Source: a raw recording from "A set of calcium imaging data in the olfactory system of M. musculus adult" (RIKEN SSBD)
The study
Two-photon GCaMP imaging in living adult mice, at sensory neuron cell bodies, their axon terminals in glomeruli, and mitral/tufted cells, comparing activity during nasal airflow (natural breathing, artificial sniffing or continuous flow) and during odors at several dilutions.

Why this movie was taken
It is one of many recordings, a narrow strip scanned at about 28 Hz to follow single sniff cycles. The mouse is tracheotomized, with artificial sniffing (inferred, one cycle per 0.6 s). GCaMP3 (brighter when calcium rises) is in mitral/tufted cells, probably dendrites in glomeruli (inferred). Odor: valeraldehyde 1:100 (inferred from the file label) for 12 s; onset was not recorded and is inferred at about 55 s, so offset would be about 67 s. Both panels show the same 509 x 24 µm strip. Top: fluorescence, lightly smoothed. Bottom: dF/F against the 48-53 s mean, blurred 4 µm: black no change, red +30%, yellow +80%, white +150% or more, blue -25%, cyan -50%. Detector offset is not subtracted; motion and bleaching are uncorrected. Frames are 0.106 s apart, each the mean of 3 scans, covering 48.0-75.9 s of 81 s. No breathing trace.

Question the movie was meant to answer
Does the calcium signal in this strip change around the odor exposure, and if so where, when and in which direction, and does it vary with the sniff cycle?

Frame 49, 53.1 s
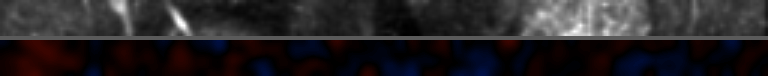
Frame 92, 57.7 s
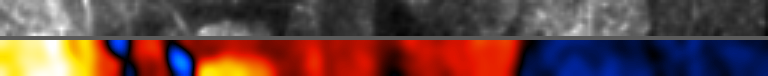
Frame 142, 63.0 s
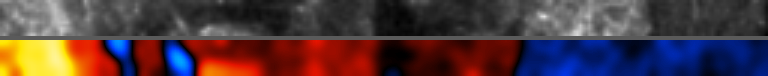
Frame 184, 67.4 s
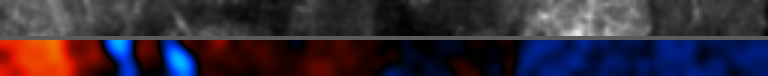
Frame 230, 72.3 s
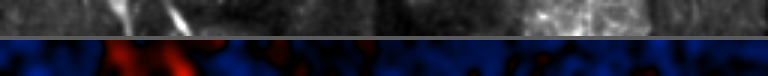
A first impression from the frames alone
Two shafts lose much of their resting signal during odor, as if tonically active cells were silenced. Both bright shafts fade to faint lines within about 2 s while tissue around them brightens, and the map falls to roughly -40%. GCaMP3 is dim at low calcium and detector offset was not subtracted, so so large a fall suggests substantial resting calcium, probably ongoing firing. The shafts differ in time: the second is half gone by about 56.2 s, while the first briefly brightens and halves near 57 s. The notes report another trial in which the second stayed bright while the first dimmed, so the silencing may depend on cell or network state.

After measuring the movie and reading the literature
Odor strongly dims two constantly bright dendrites
In the smell center of a mouse, two bright nerve-cell branches lost most of their calcium-dependent glow during an odor, one in 4 of 4 recordings and the other in 3 of 4, the exception being a recording in which that branch had begun brightening before the odor.

What could not be tested comes first: these are two shafts in one field, with one odor and dilution, and there is no structural channel, z-stack, spike recording, drug or no-odor trial. The fall in calcium signal is seen; its cause is not.

Mitral and tufted cells carry the olfactory bulb's output, and many are active at rest in time with breathing. Suppression is hard to see by calcium imaging unless resting calcium is high. These shafts appear to have that. Before odor both pulse with each 0.6 s artificial sniff [11]. With valeraldehyde, A falls in 4 of 4 trials and B in 3 of 4. The remaining signal is 0.17-0.39 of baseline for A and 0.19-0.28 for B, depending on background treatment [34]. Even unsubtracted, it falls to 0.37-0.58 [34]. Pulsing almost vanishes [11], and recovery proceeds at sniff pace in 7 of 7 falling shaft-trials [34]. A falls 0.5-0.95 s after B in 3 of 3 trials where both fall [11]. A rises first in 3 of 4 trials, not in movie 25 [34].

A shared focus shift is unlikely. Texture at right and middle persists [10], simulated 2 px shifts change B by under a tenth [34], and in movie 22 A goes dark while B, in the same plane, stays bright [7, 12]. The dim residual of B does shift by about 1 um [21], so a small movement is not excluded. Reduced firing is the likely cause, and synaptic inhibition is plausible, but reduced sensory drive remains possible because the parent glomeruli are unidentified.

The exception is movie 22, 1 of 4. B starts rising at 52.5 s, before the left glomerulus responds at 55.4 s [11, 33]. It dips near 59 s, then climbs during odor to a flat 1.3x that lasts to the end of the excerpt [7, 33]. A and the right glomerulus keep pulsing after odor [11], so the change looks specific to B and not field-wide. Unclipped pixels agree [15]. However, the plateau sits at a ceiling B also touches in other trials [34], so the sensor itself may be saturated and hide pulsing. A reversible disturbance is at least as likely as self-sustained activity.

Odor suppression of mitral/tufted cells is known; the nearest paper opened is PMC6597857 [19], which also notes that detecting it depends on baseline activity. Spontaneous switches of firing pattern are known in slices [32], and persistent firing in the accessory bulb [27]. The single escape may be new, but one event cannot establish it. The source paper was not available [5].

Next: inspect every trial and dilution for further escapes, add a calcium-independent channel, and trace and record shaft B.

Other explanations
1. Both shafts leave the focal plane: about 4%. Against: movie 22 dissociation [7, 12], stable texture and width [10], in-plane shifts of 2 px change B by only 7-8% in simulation [34]. A z-shift was not directly testable.
2. Bleaching, absorption: about 1%; full recovery, neighbours brighten [7].
3. Background subtraction creates the fall: excluded as sole cause, since raw signal also falls to 0.37-0.58 [34].
4. Reduced sensory drive (receptor inhibition, antagonism, adaptation) as main cause: about 30%. Parent glomeruli are not identified. A's early rise argues against it for A in 3 of 4 trials only.
5. Depolarisation block: about 5%; should leave calcium raised (inference).
6. Not mitral/tufted neurites: about 5%; identity rests on the record.
B's high state in movie 22: self-sustained cell activity about 35%; reversible light or mechanical disturbance about 40%; local z-change about 10%; other 15%. Indicator saturation may hide sniff modulation in any of these: plateau 0.813 (SD 0.005) lies at the ceiling reached as single-frame maxima by B in movies 21 and 23 (0.815, 0.826) [34].

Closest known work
Nearest opened: PMC6597857 (passages [19]), two-photon GCaMP6f in mitral/tufted cells with artificial inhalation. It notes that earlier reports find odor suppression of ongoing activity in about a third of cells, and that its detection in calcium depends on baseline activity. Same kind. Here the difference is the depth (61-83%) and reproducibility in two shafts, plus one escape.
PMC11908152 (passages opened [26]): excited and suppressed mitral/tufted glomeruli in the same field; glomerular averages, awake.
PMC5890244 (abstract and passages opened [29]): excitatory and inhibitory responses of sister cells; recorded activity of cells, not shaft calcium.
PMC13116878 (passages opened [24]): airflow-influenced basal glomerular activity that permits decreases; not single neurites.
PMC11275187 (passages opened [32]): about 5% of slice mitral cells switch firing pattern spontaneously, with long-lasting depolarisations; nearest to B's switch, but in vitro and without odor.
PMC4684409 (passages opened [27]): persistent firing in ACCESSORY bulb mitral cells; cites persistent activity in main-bulb mitral cells in vivo, which I did not open.
PMC7378796 (passages opened [31]): sniff-locked single-cell calcium signals.
PMC4219419 [25], PMC3610170 [20]: opened passages did not settle it. PMC6474342 (Economo 2016) and PMC6622135: not openable [28, 30].
Left as new: possibly the escape in 1 of 4 trials; the suppression itself is known.

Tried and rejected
Common plane shift, bleaching and field-wide dimming as the cause [7, 10, 12]. Background subtraction as sole cause [34]. Field-wide network state for the escape: A, the left and the right glomerulus respond as in other trials [7, 15]. 
Display clipping as the cause of B's flat plateau: pixels never near white also lose modulation (0.0376 to 0.0032-0.0076) [15], but this does not exclude saturation of the sensor itself.
Results that limit the reading: detector offset estimated from the two panels was inconsistent [15]; the tile search found 4-8 tiles losing modulation in ordinary trials against 18 in movie 22, so it is noisy and some of the 18 lie away from B [33]; A's early rise fails in movie 25 [34]; B's sniff modulation was already fading before odor in movie 22 [15]; B's surround also rose to 1.15 there (0.96-0.99 elsewhere), probably spill from B [34].
Could processing have made it? Gamma, smoothing, 8-bit clipping and video compression alter size, not the presence of a fall that returns with odor offset. Averaging 3 scans leaves about 5.7 frames per sniff, enough to follow it. The excerpt hides 0-48 s and 76-81 s, so how B's state began earlier or ended is unseen.

